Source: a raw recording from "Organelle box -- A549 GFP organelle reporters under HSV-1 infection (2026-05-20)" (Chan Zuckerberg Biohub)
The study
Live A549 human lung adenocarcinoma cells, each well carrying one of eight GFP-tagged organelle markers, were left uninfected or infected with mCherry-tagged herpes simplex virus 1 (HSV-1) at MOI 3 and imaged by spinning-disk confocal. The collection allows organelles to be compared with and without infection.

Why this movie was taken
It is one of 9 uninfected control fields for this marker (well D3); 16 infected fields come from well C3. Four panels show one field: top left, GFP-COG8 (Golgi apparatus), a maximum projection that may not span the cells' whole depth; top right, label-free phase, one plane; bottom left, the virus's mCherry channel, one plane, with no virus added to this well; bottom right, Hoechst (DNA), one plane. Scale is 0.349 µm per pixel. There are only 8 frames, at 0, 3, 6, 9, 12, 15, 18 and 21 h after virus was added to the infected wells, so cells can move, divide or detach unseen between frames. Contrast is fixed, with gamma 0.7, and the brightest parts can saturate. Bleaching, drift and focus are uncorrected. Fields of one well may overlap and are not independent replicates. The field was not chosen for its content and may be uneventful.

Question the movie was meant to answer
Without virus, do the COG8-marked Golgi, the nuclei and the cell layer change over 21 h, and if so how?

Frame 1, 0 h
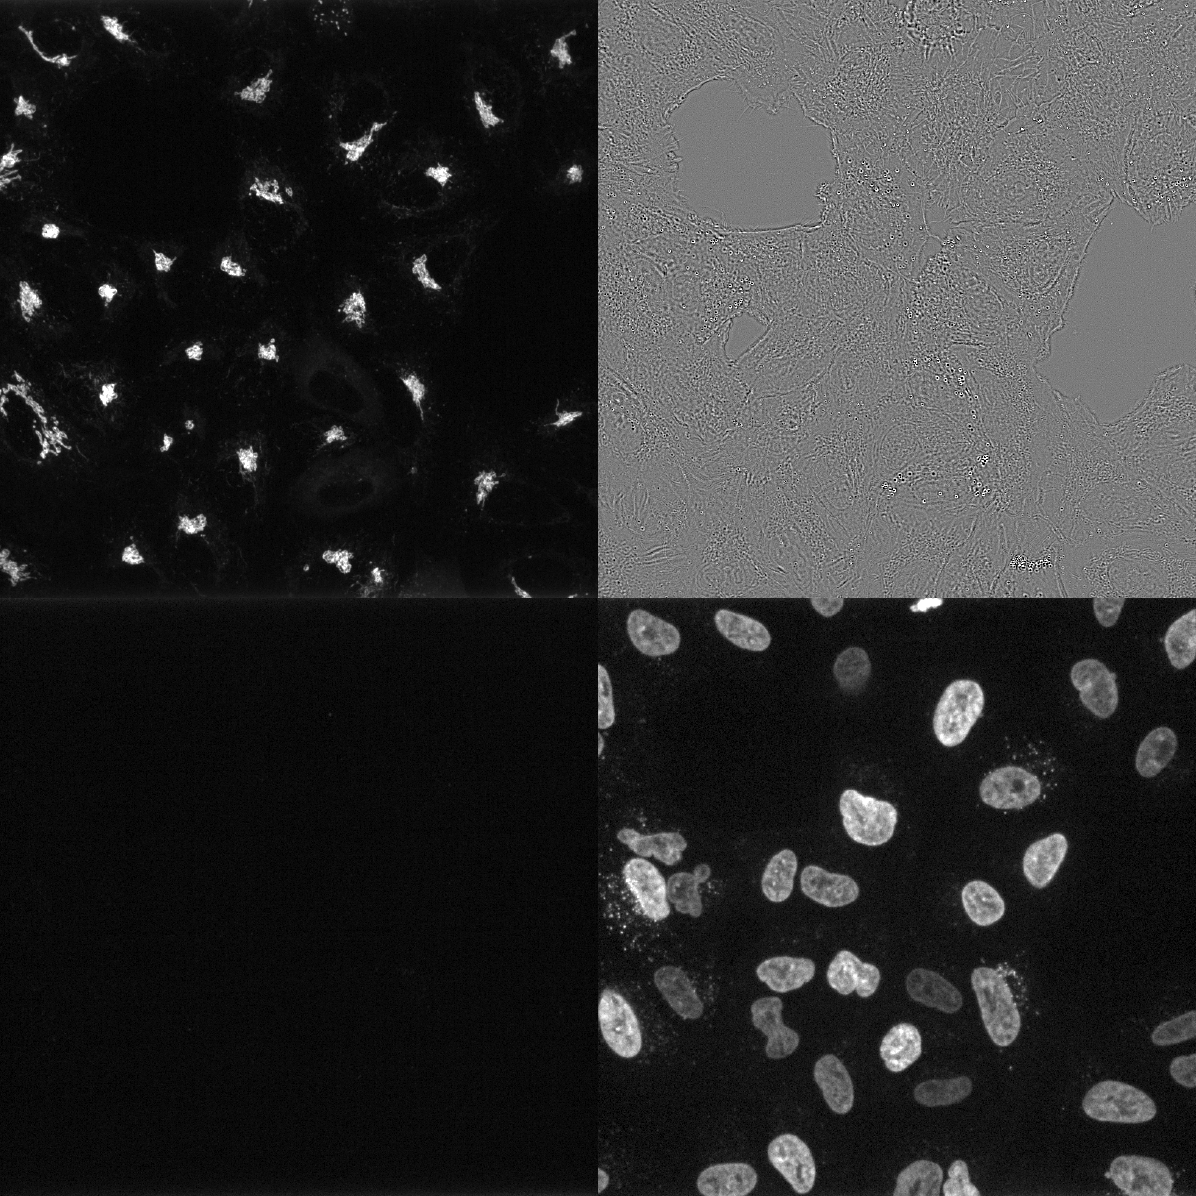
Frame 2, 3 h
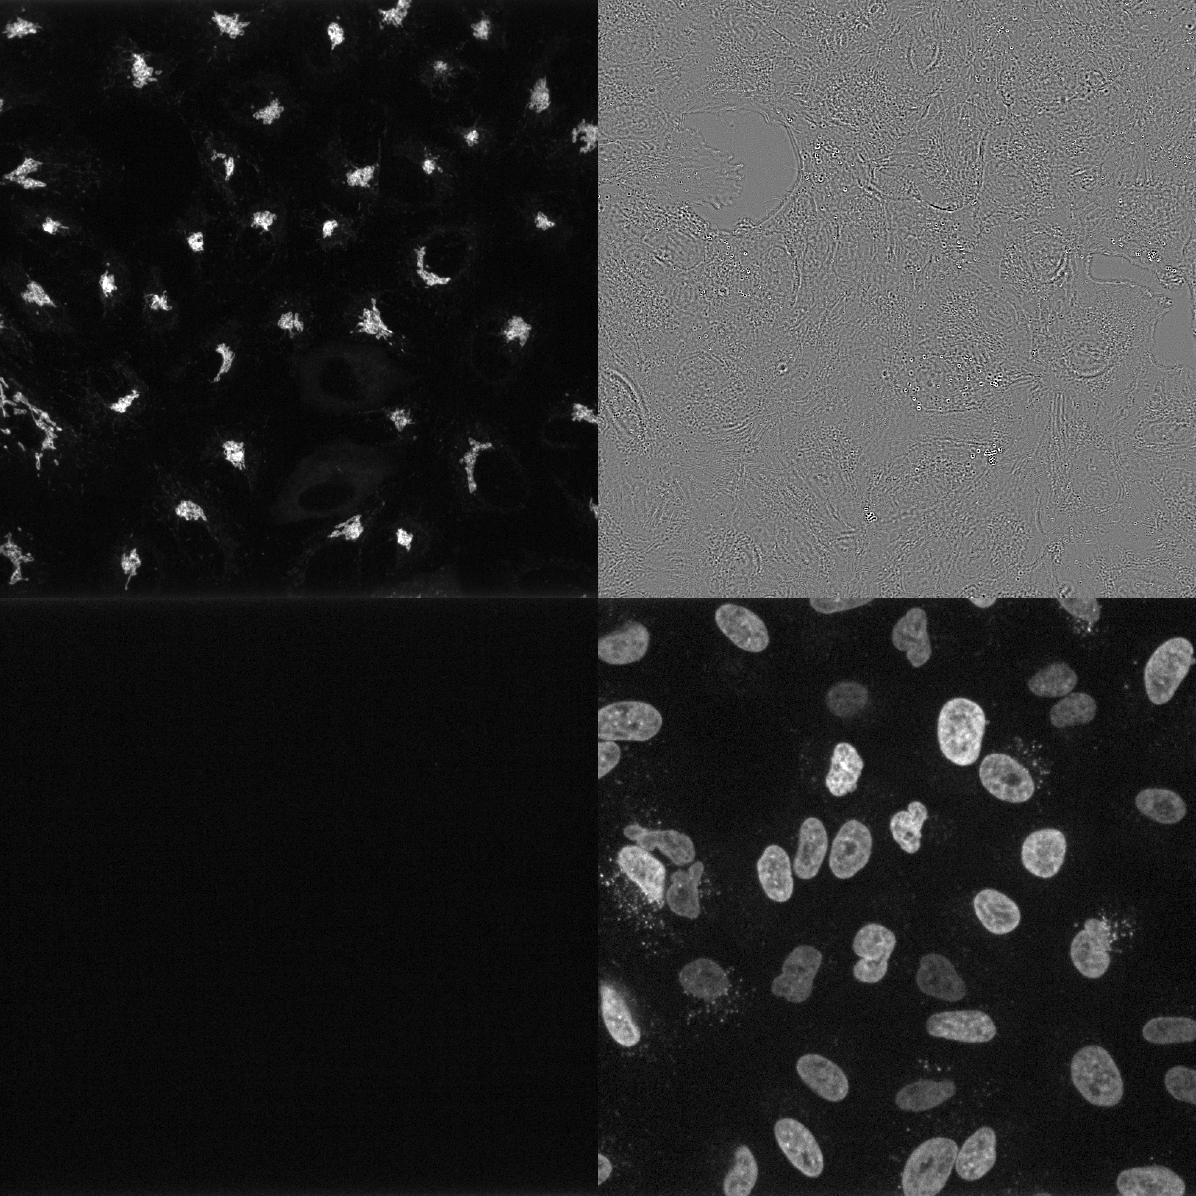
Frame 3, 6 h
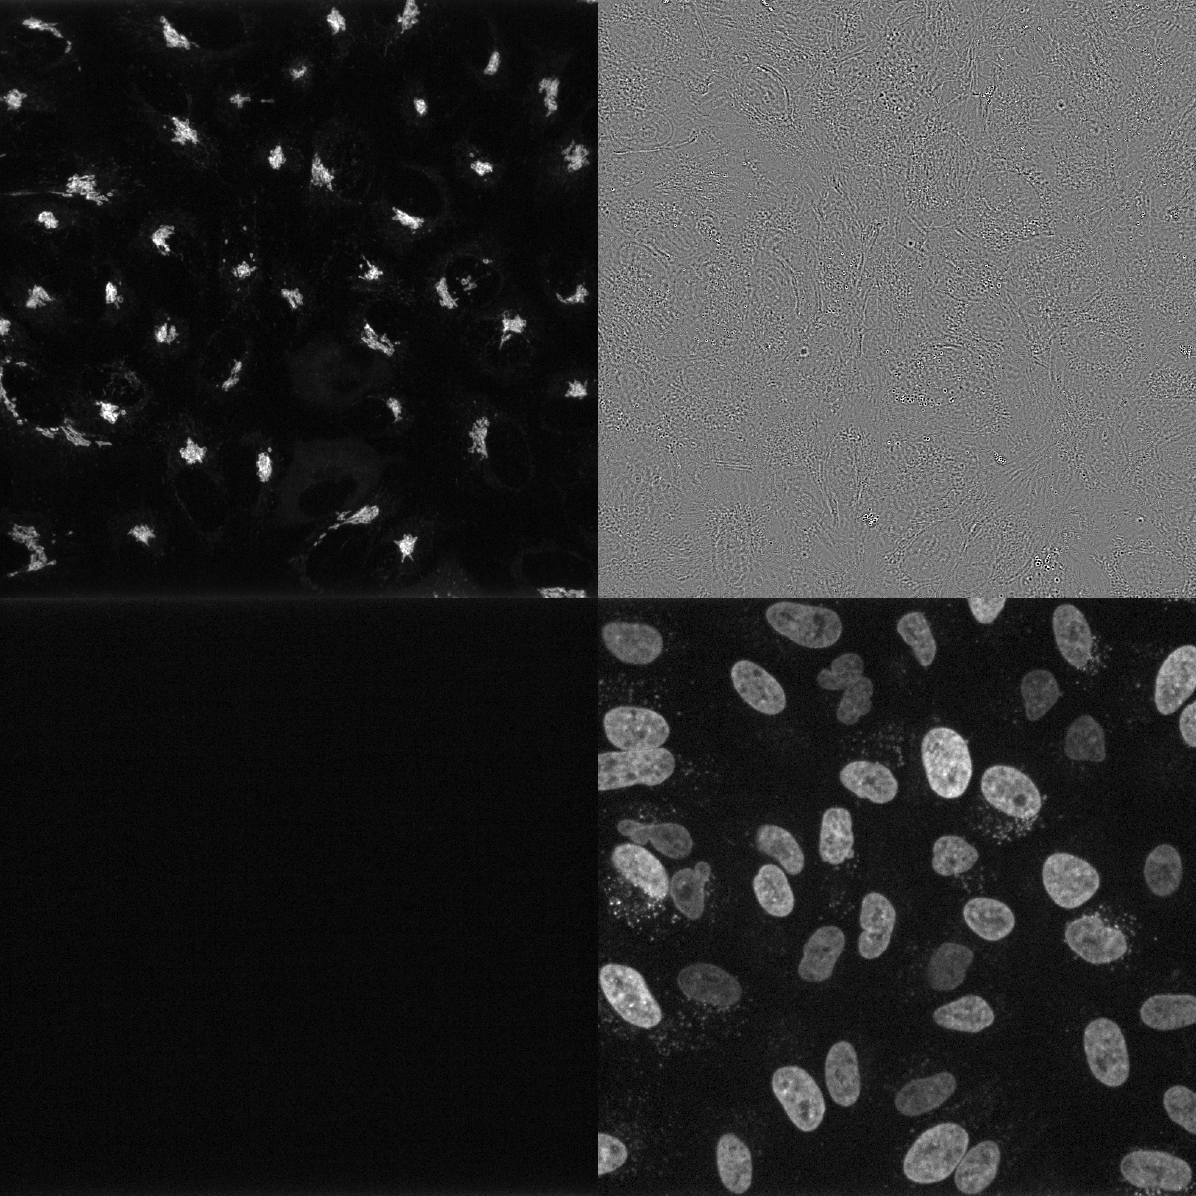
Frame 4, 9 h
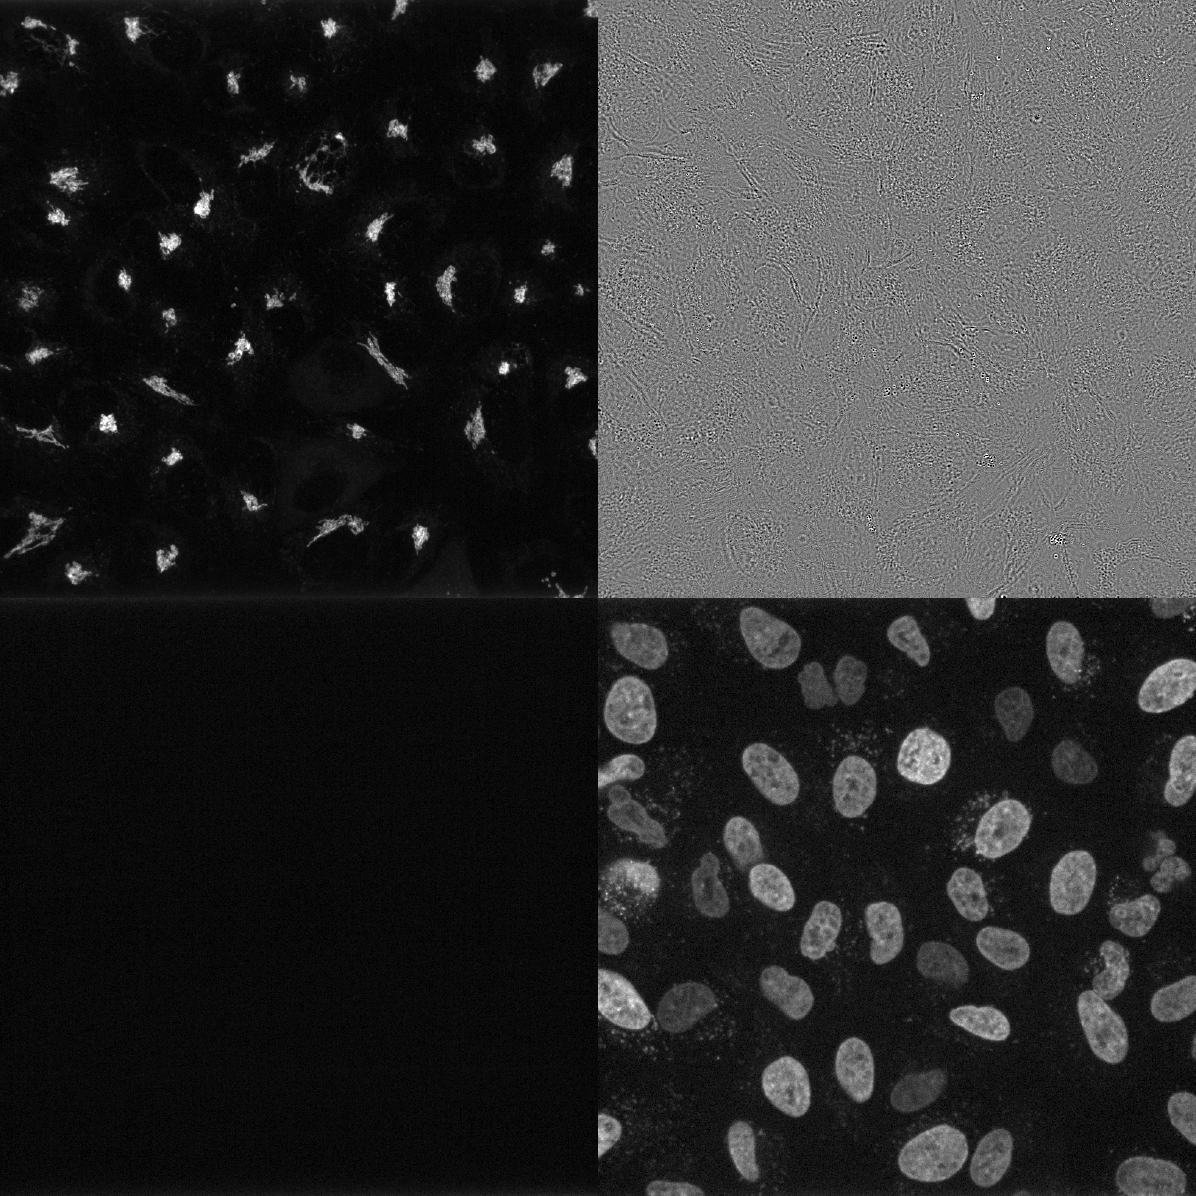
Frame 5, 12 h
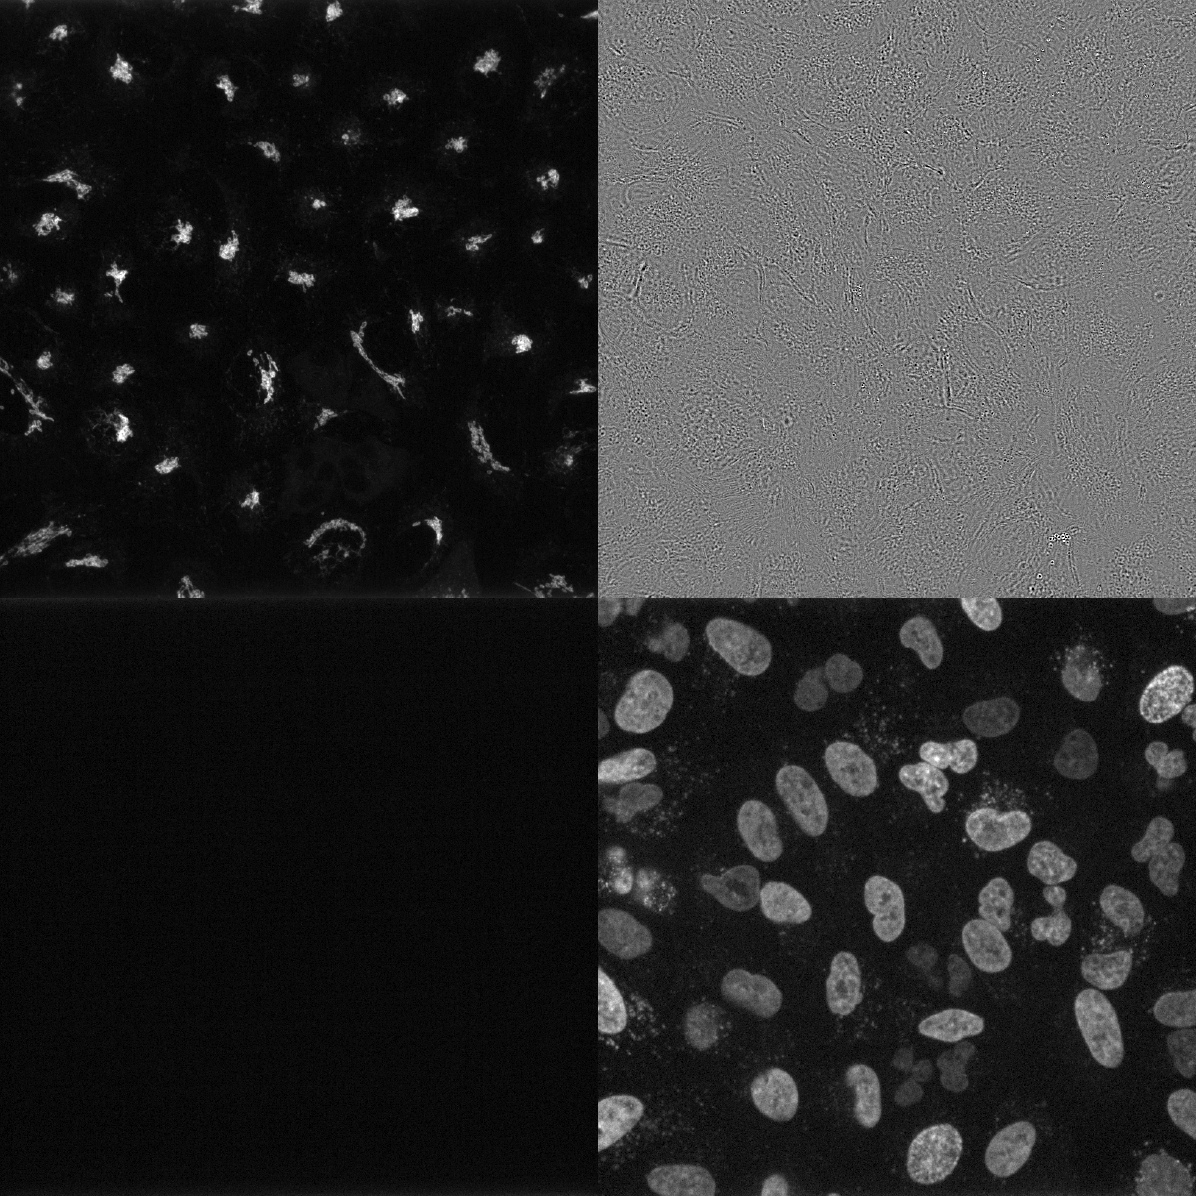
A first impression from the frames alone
Two neighbouring cells with no COG8-marked Golgi have dim nuclei, appear to divide in the same interval, and pass on the trait. Seen: both cells show diffuse haze without a Golgi mass at 0 h, and the nuclei at those sites are among the dimmest in the Hoechst channel. Both nuclei are single at 9 h and paired or clustered at 12 h. The descendants stay hazy and dim to 21 h. Inference: adjacency, shared phenotype and similar division timing suggest sisters from a variant subclone rather than two chance low expressers. Possible causes are cleaved or unbound GFP-COG8, loss of a COG partner needed for membrane recruitment, or autofluorescence in a GFP-negative cell. The dim DNA signal could reflect dye efflux. If COG8 is truly off the Golgi, its apparent tolerance through a division would be informative.

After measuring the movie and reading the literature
Two Golgi-marker-less cells pass on a faint haze
In one control field, two neighbouring cells show a faint cytoplasmic glow in place of the bright Golgi marker and leave glowing daughters after dividing; the cause was not tested, a faulty or foreign tag is the likeliest, and their dim DNA stain also occurs in many cells with a normal marker.

The cause of this phenotype was not tested and cannot be here: there is no parental control, no stain and no lineage before 0 h. What is established is one cluster of two cells, plus an incomplete third patch at the edge, beside about 35 Golgi masses. Four independent fields, with about 127 Golgi masses at 0 h, contain none.

The first reader saw correctly. Two neighbouring A549 cells lack the bright COG8-marked Golgi and carry a weak, grainy cytoplasmic glow around a dark nucleus. At 0 h their perinuclear signal is 21 and 23 against a median of 11.2, the highest two of 25 scored. Their Hoechst is 0.37 and 0.41 of the median, the lowest two, though not at later times. Nuclear edges are as sharp as others' at 0 h, so defocus does not explain it. Each has one nucleus at 9 h and more at 12 h; hazy daughters remain at 21 h. Division is inferred, as no mitotic figure was caught. The overlapping field D_3_3 shows the same cells, ruling out a one-acquisition artefact without adding a case.

Two interpretive links weaken. By 9 h five of the seven dimmest nuclei have an ordinary Golgi, so low Hoechst is not a mark of haze. A549 is known for ABCG2-linked, changeable low Hoechst staining. Shared division timing is weak because the nuclear count jumped from 55 to 72 in that interval. Sisterhood is plausible, not seen.

The nature of the haze remains open. Nuclear exclusion argues against free GFP. It is about three times ordinary cytoplasm, and it matches mitotic cells whose Golgi has dispersed (net 12-20), so a normal amount of unbound reporter would do. Against this, it fades less than neighbouring Golgi signal, which favours autofluorescence, though saturation and growth confound the test. Similar diffuse levels also occur in a few cells with a Golgi. I put reporter impurity at 55%, autofluorescence at 25%, true COG8 release at 11%. A projection could miss a Golgi outside the stack, but hardly in eight frames, two fields and all daughters.

The nearest papers cover the parts: mixed alleles in tagged cells, low-Hoechst A549 cells, and normal proliferation of HEK293T cells lacking single COG subunits. Only this instance is new. Its use is a caution: rare marker-less cells should not be scored as Golgi loss in infected wells.

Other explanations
1. Autofluorescence of a reporter-negative cell, about 25%. FOR: grainy, perinuclear, nucleus-excluded; haze detector mean falls about 12-20% from 0 to 9 h (upper 15.4 to 12.3, lower 15.1 to 13.5; D_3_3 15.5 to 13.0 and 15.7 to 13.2) against 24% for neighbours' Golgi mean pixel and 39% for per-mass total. AGAINST: about three times the net cytoplasm of typical Golgi-positive cells, which should share autofluorescence. Saturation, growth and Golgi shape confound the fading test.
2. ABCG2-high cell with dye efflux and riboflavin glow, about 4%. FOR: efflux known in A549, riboflavin glow in glioblastoma. AGAINST: most dim nuclei have no haze and a normal Golgi; leaves the missing marker unexplained.
3. True release of intact COG8 from the Golgi, about 11%. FOR: haze level equals that of mitotically dispersed reporter; summed haze 84,000-118,000 at 3 h against a median Golgi mass of 155,000, a lower bound. AGAINST: both use a maximum projection; no partner stain; rare; no way to separate it from a faulty tag.
4. Free or cleaved GFP, about 3%: should enter the nucleus.
5. Artefact, about 2%. A maximum projection could drop a Golgi lying outside the stack, and inflates noise-level haze, but would have to do so in 8 frames, two fields and all daughters beside normal neighbours. No averaging is used; Hoechst dimness is single-plane, with edges as sharp as others at 0 h.
6. Mitotic Golgi dispersal: excluded for 0-9 h; nuclei are interphase in four consecutive frames.
Similar diffuse levels occur in a few Golgi-POSITIVE cells (D_3_4 at 21 h, net 11.9; C_3_10 at 0 h, net 14.0), so it is the missing Golgi, not the haze level, that is unusual.

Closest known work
PMC5113006 (opened, part), nearest for the dim nuclei: A549 side population linked to ABCG2, about 18-20% before passage, continuous and not a fixed subclone. Same line and dye; differs: flow cytometry, no Golgi marker.
PMC11037917 (opened, passages), nearest for the faulty marker: tagged clones carry tag, mutated-tag, indel and wild-type alleles; random integration gives uneven, silencable expression. Differs: iPSC, other genes; whether this system was used here is unknown.
PMC4813393 (opened, passages): HEK293T lacking single COG subunits, proliferation unchanged. So tolerance of COG loss through division is already known in another line; differs: knockouts, not displaced GFP-COG8.
PMC7920313 (opened, passages): ABCG2-mediated riboflavin autofluorescence in glioblastoma; differs: cell type, no Golgi marker.
PMC8443394, PMC4935880, PMC2234429 and PMC8484713: search hits only, not opened.
Left as new: only this instance, two COG8-reporter A549 cells with non-Golgi haze kept through a division.

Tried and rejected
- D_3_3 as an independent repeat: rejected, same cells.
- Field-wide link of low Hoechst with haze: not found here; D_3_4 even shows a positive correlation at 0, 3 and 6 h (rho 0.39-0.46, p 0.01-0.04), D_3_5 at 6 h (0.38, p 0.03), opposite to the proposed trait.
- Golgi pixels within 20 px of a nucleus as a per-cell test: unreliable; neighbours' Golgi gave 107-357 for the hazy cells at 6-9 h. Golgi absence was judged by eye.
- Haze detector: found both cells in frames 1-4 of both overlapping fields (positive control), but also Golgi halos, mitotic and Golgi-positive cells; the main hits outside were viewed one by one, not every hit.
- Apparent Golgi-less dim nuclei in D_3_5: (102,316) at 6 h has small scattered marker and no haze; (540,254) at 9 h is a faint body beside a mitotic plate, and normal Golgi masses are there at 12 h.
- Region growing merged both cells at 0 h, and one 12 h patch fell on nuclei (2.7); values not used.
- Bleaching as a GFP-versus-autofluorescence test: inconclusive.
- Nuclear counts are over-segmented; relative timing only.
- Phase is too featureless to outline cells.

